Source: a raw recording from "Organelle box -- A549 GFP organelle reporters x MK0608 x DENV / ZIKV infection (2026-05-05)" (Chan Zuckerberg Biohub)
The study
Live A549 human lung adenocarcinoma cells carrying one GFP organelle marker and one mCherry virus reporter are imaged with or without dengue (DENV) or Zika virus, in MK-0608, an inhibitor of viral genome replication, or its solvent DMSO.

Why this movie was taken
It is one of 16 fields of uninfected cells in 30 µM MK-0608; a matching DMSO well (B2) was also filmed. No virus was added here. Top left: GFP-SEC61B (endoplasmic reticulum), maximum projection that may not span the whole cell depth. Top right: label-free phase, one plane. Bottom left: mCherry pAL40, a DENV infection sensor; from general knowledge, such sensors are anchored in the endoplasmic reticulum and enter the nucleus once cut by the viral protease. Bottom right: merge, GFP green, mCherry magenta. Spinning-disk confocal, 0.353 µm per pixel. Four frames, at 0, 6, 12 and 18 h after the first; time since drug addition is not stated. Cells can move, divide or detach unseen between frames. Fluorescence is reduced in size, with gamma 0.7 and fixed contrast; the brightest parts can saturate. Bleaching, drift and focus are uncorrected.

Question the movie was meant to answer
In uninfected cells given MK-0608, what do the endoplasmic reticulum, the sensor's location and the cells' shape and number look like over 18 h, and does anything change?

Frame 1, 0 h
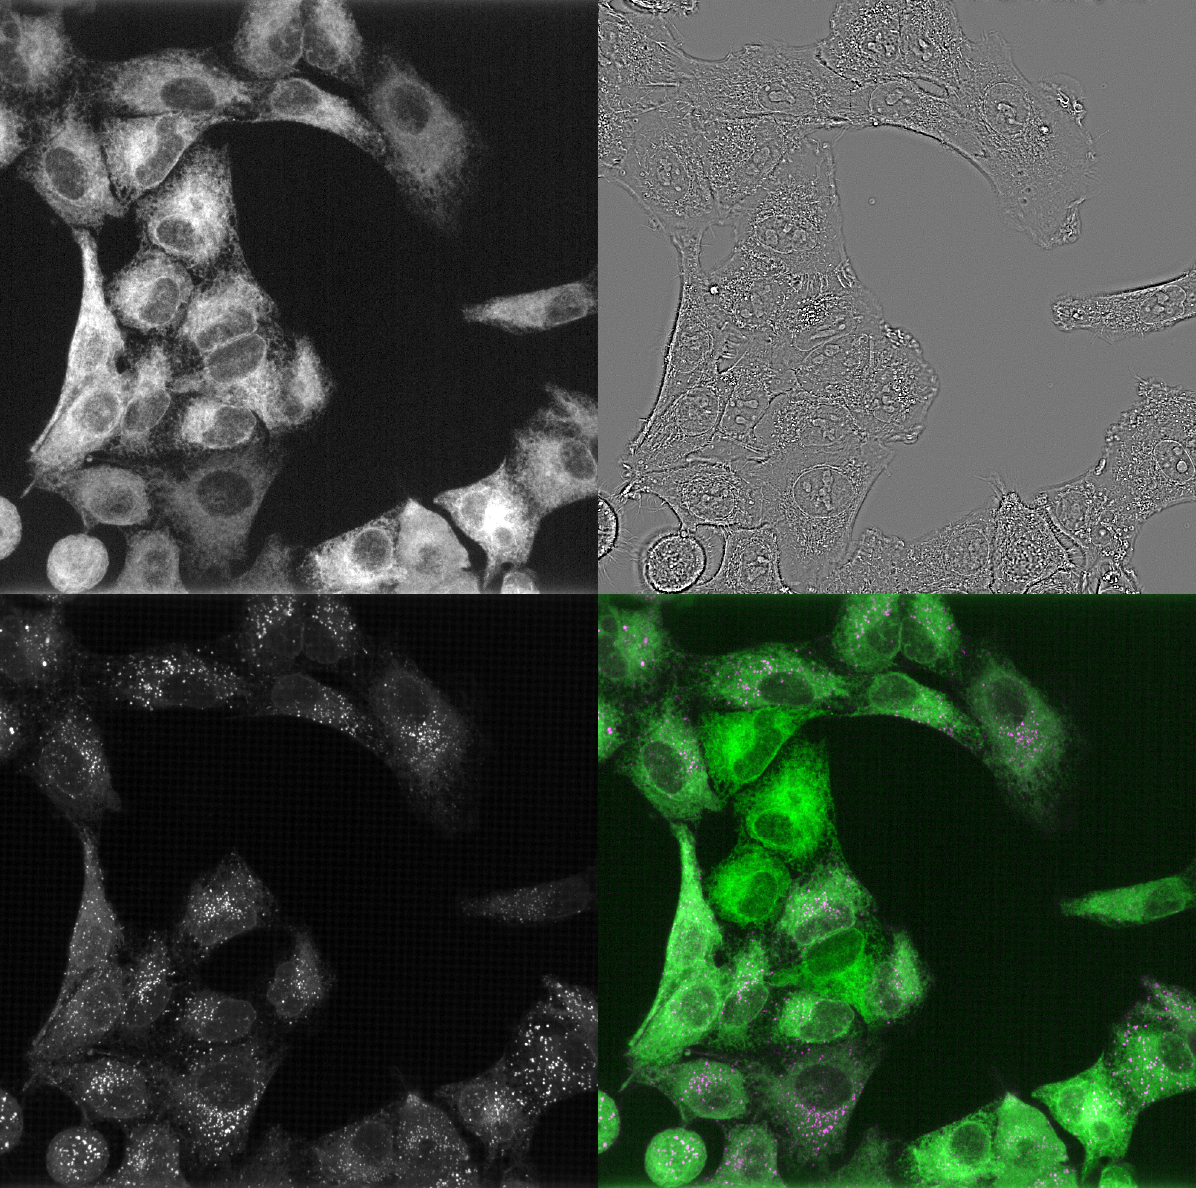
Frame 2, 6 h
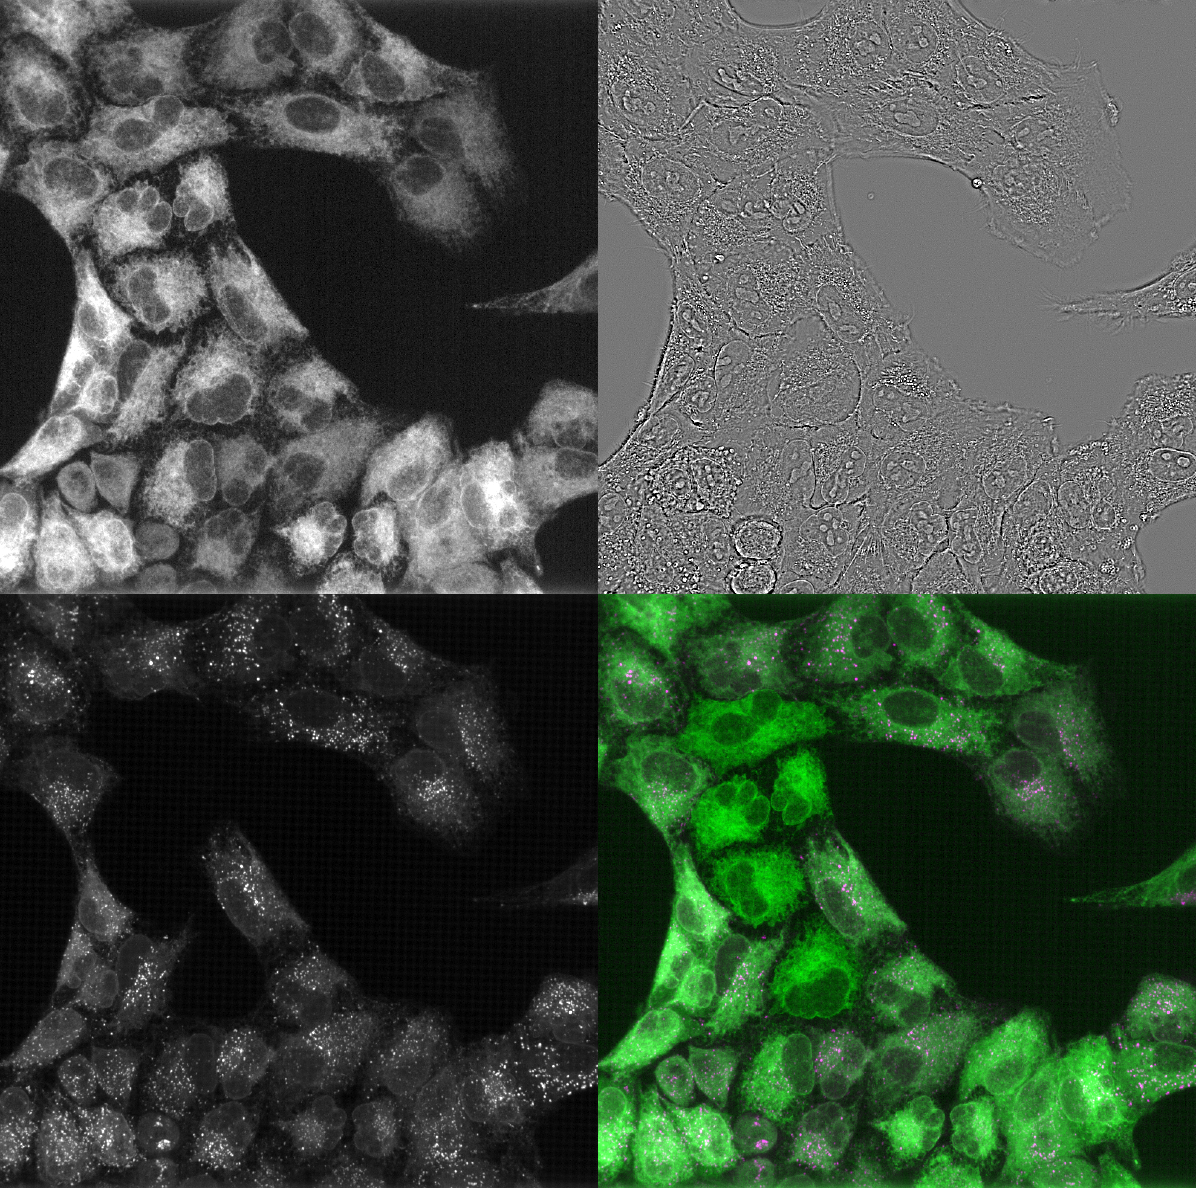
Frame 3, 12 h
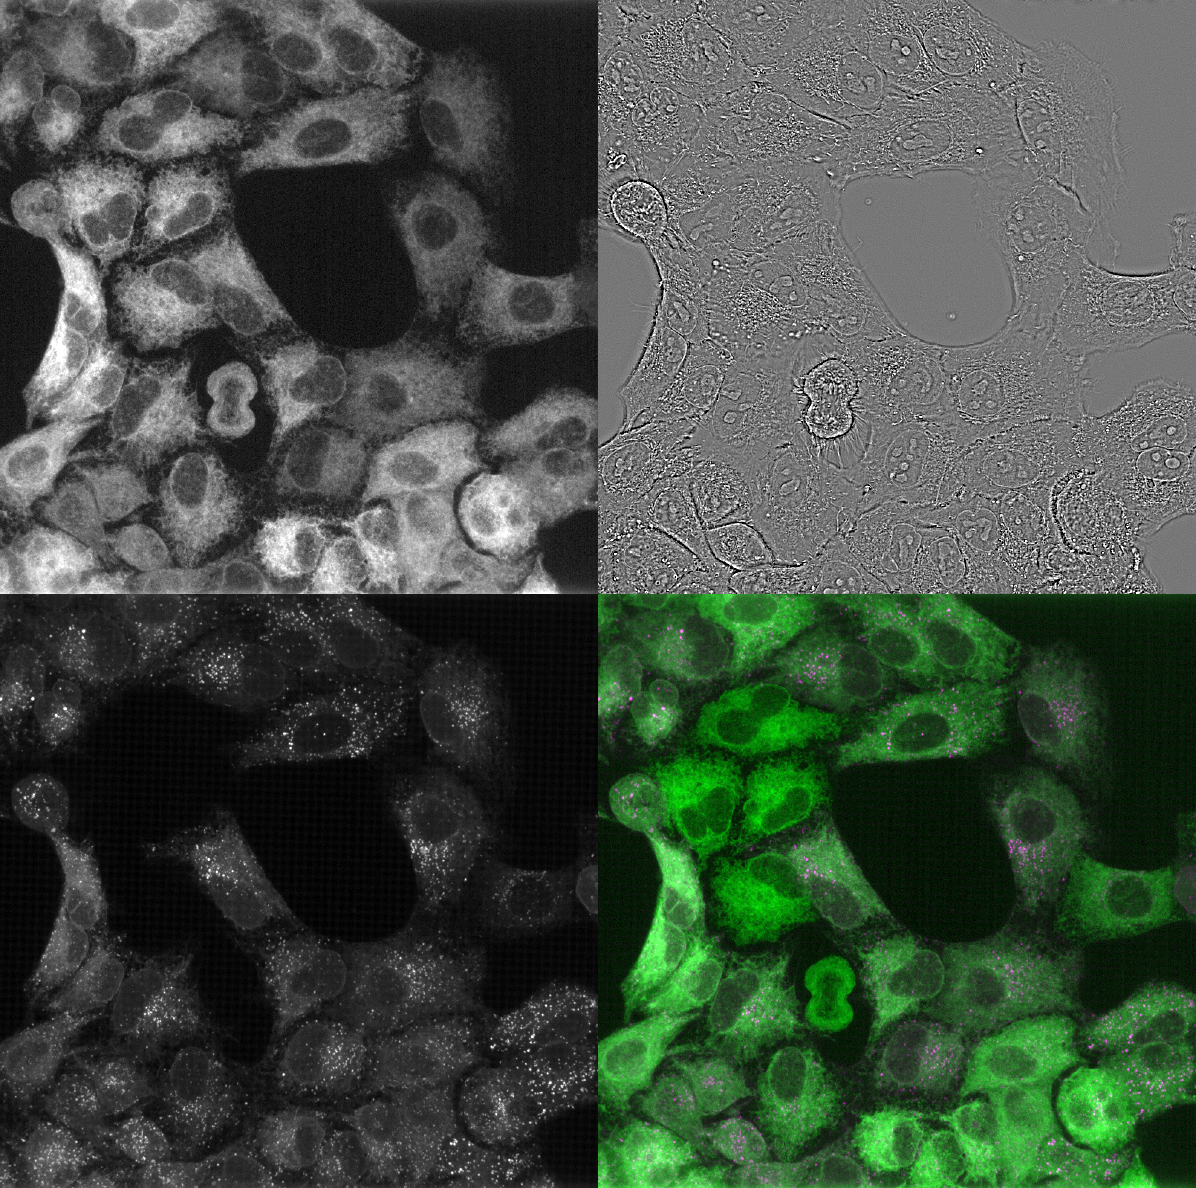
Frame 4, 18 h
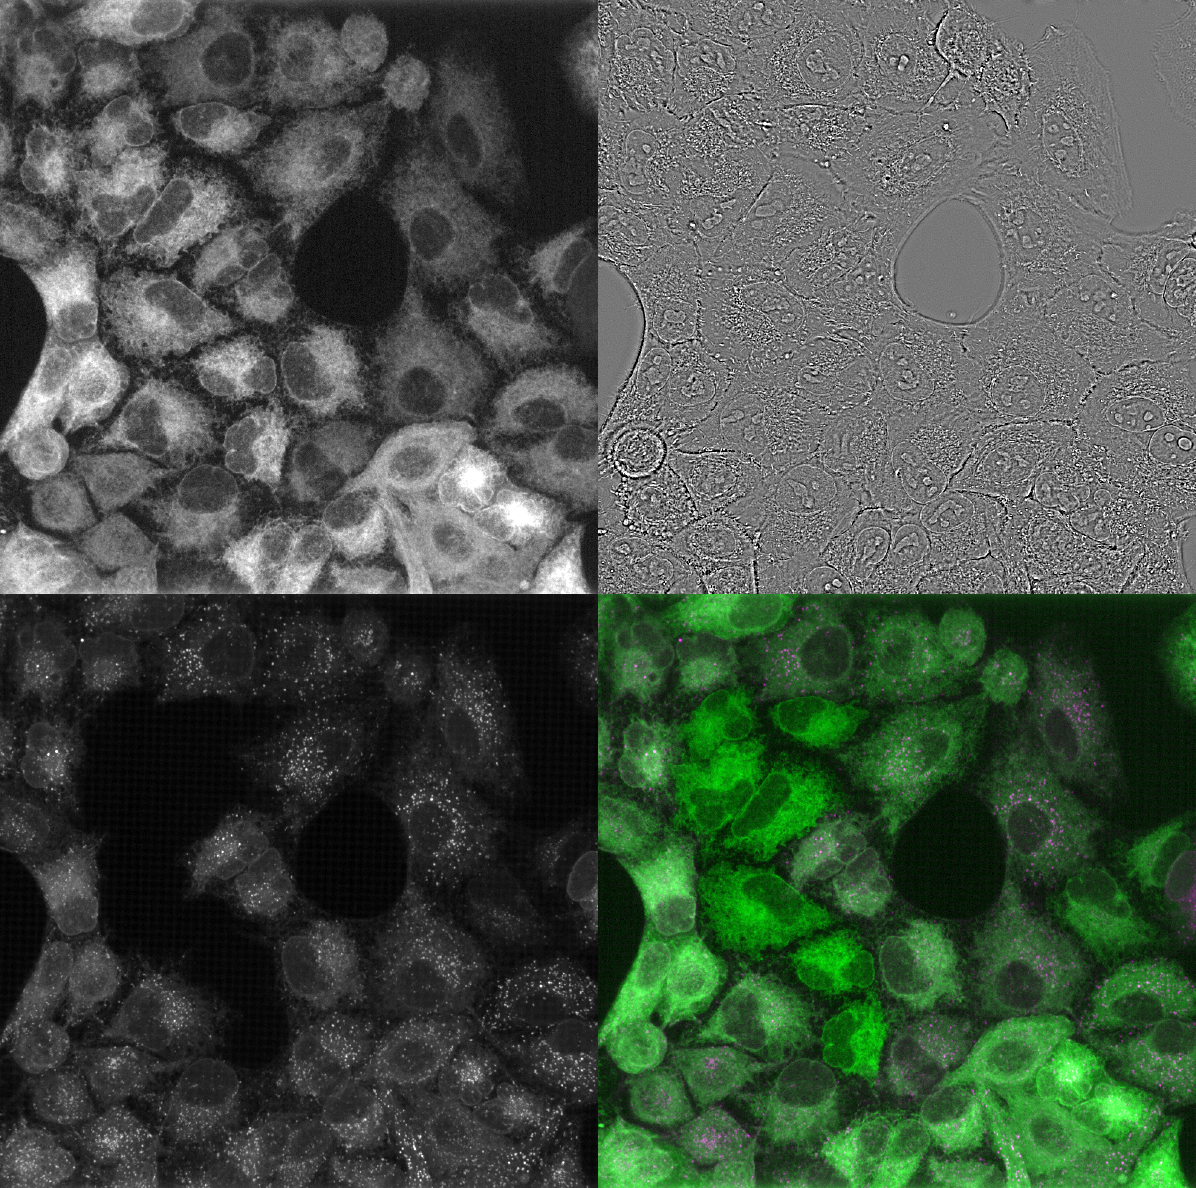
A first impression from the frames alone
A multilobed nucleus around an ER-dense centre persists through rounding and reappears in two successors. From the first frame this cell has a nucleus in several lobes beside unusually dense SEC61B. At 12 h it is rounded, yet SEC61B still rims several nuclear compartments. At 18 h two cells occupy its place, and both have lobes arranged around a saturated ER focus. A typical mitotic A549 cell would have lost its nuclear envelope while rounded, as the dividing cell at 12 h appears to have done. The persistence suggests a heritable state, such as a multinucleate or chromosomally unstable lineage, or strong microtubule-organising-centre pull that gathers ER and indents the envelope. Rounding without envelope breakdown could also be early prophase, contraction or failed mitosis. Identity across 6 h gaps is inferred from position and brightness.

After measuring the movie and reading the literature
Lobed daughter nuclei do not need lobed mothers
One bright cell with a nucleus in several pieces rounds up and is apparently replaced by two daughters with lobed nuclei, but four other cells that each had a single compact nucleus also left at least one lobed daughter, so this one sequence is not evidence of an inherited state.

Limits first: there is no DNA, lamin or centrosome marker, no z-stack and no frame between the 6 h steps. Inheritance, mitotic stage and mechanism cannot be tested here.

The first reader described the images correctly. One ER-bright A549 cell has two nuclear compartments at 0 h and three at 6 h; at 12 h it is partly rounded with three still rimmed by SEC61B; at 18 h two cells with lobed nuclei around saturated ER foci fill its place. Brightness, neighbours and two near-equal GFP halves make a division between 12 and 18 h likely, but the lineage is inferred and total GFP is not conserved across frames.

The reading of a heritable state is not supported. In 4 of 4 apparent divisions where a single compact nucleus was visible one frame earlier, at least one daughter was lobed, and in 3 of 4 both were. Two are in this movie, two in DMSO. Lobed daughters therefore do not require a lobed mother. Across 16 apparent newborn pairs, 10 had two lobed nuclei, 3 had one and 3 had none. These pairs were chosen and scored by eye, unblinded, which may favour lobed ones.

Several counts limit this. Only 4 of 8 followed daughters were smoother by the next frame; 4 of 8 stayed lobed, so lobing is not simply transient. At least one lobed daughter appeared in 9 of 9 MK-0608 pairs but 4 of 7 DMSO pairs. With one well each this is not a drug effect, but it does not exclude one. Lobing occurs without the drug.

The 12 h rims do not show an envelope surviving mitosis. Of 11 other rounded or compact cells, 5 have a rimless dark chromosome zone, including the telophase neighbour; 2 compact cells keep a rim and 4 are unreadable. The target was most simply caught before envelope breakdown, or contracted. Sampling every 6 h alone could create the appearance of persistence. Projection and saturation can exaggerate separation and foci, although phase also shows lobed outlines at 6 and 18 h.

The nearest paper opened, PMC4350100, reports lobulated G1 nuclei after YB-1 knockdown in HeLa. Micronucleated HeLa cells producing micronucleated daughters is also reported (PMC2851613; PMC9968706). What remains new is only the occurrence of such shapes in these A549 fields. Whether the target's separate compartments are inherited stays open: the four mothers had single nuclei and cannot test it. The deciding experiment is H2B and lamin imaging every few minutes, comparing daughters of single-nucleus and multi-compartment mothers, scored blind.

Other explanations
1. Inherited multinucleate or unstable lineage. For: compartments before, lobes after, 1 lineage. Against: 4 of 4 single-nucleus mothers also left lobed daughters, so the sequence is not diagnostic. No smooth-versus-lobed mother comparison was possible. About 20%, overlapping with the main explanation.
2. Envelope kept through mitosis. For: rims in 1 frame. Against: 5 of 11 other rounded or compact cells lack rims; no segregating chromosomes seen in the target. About 2%.
3. Contraction at 12 h, or wrong lineage. For: incomplete rounding, 6 h gaps, 2 of 11 compact cells with rims. Against: brightness, neighbours, mirrored halves. About 15%.
4. Overlapping cells at 12 h. Against: one continuous visible edge and three compartments at both 6 and 12 h. Under 5%.
5. Centrosome pull indents the envelope. For: lobes curve round the ER focus. Untested, no marker.
6. MK-0608 changes the frequency. For: 9 of 9 versus 4 of 7. Against: present in DMSO, one well each, biased picking. Not resolved.
These overlap and do not sum to 100%.

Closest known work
Nearest opened: PMC4350100. About 20% of YB-1 knockdown HeLa cells form lobulated nuclei, assembled at G1 through faulty envelope reassembly; low nocodazole or thymidine arrest reduces them. Same: lobed nuclei after mitosis. Differs: knockdown, HeLa, mechanism tested. Left as new: only that similar shapes are seen in uninfected A549 pairs, in DMSO and MK-0608, without a mechanism.

PMC2851613 (opened, only the abstract passage returned): micronucleated HeLa cells entering mitosis gave daughters without micronuclei or, more often, with additional ones. Same: abnormal nuclei before and after division. Differs: DNA label, hydroxyurea.

PMC9968706 (opened): in HeLa, 74.7-88.9% of micronuclei persisted within a cell cycle and 10.8-24.3% were reincorporated. Differs: DNA label, genotoxic agents.

PMC8014196 (opened): review; rounding occurs during mitotic entry and continues after envelope breakdown (RPE-1 example).

PMC10308086 (opened): describes rounded nuclei immediately after mitosis, which does not match the lobed pairs here.

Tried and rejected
- 19 candidate pairs were cropped with the frame before and after. Excluded from the 16: the target, and two other6 pairs (15, 16) already two cells one frame earlier. Pair 3 follows a real telophase but its daughters' assignment is uncertain; pair 12 may not be newborn. Lineages were not confirmed.
- Threshold-watershed outlines under-segmented pair B at 6 h and the 18 h daughters.
- Integrated GFP as a lineage test: limited by saturation and not conserved.
- Phase for condensed chromosomes at 12 h: inconclusive.
- A blind, unselected lobed-nucleus rate in DMSO versus drug: not done.
- My first draft said lobing is routine and usually relaxes, and that the drug is not needed. Narrowed after the count.

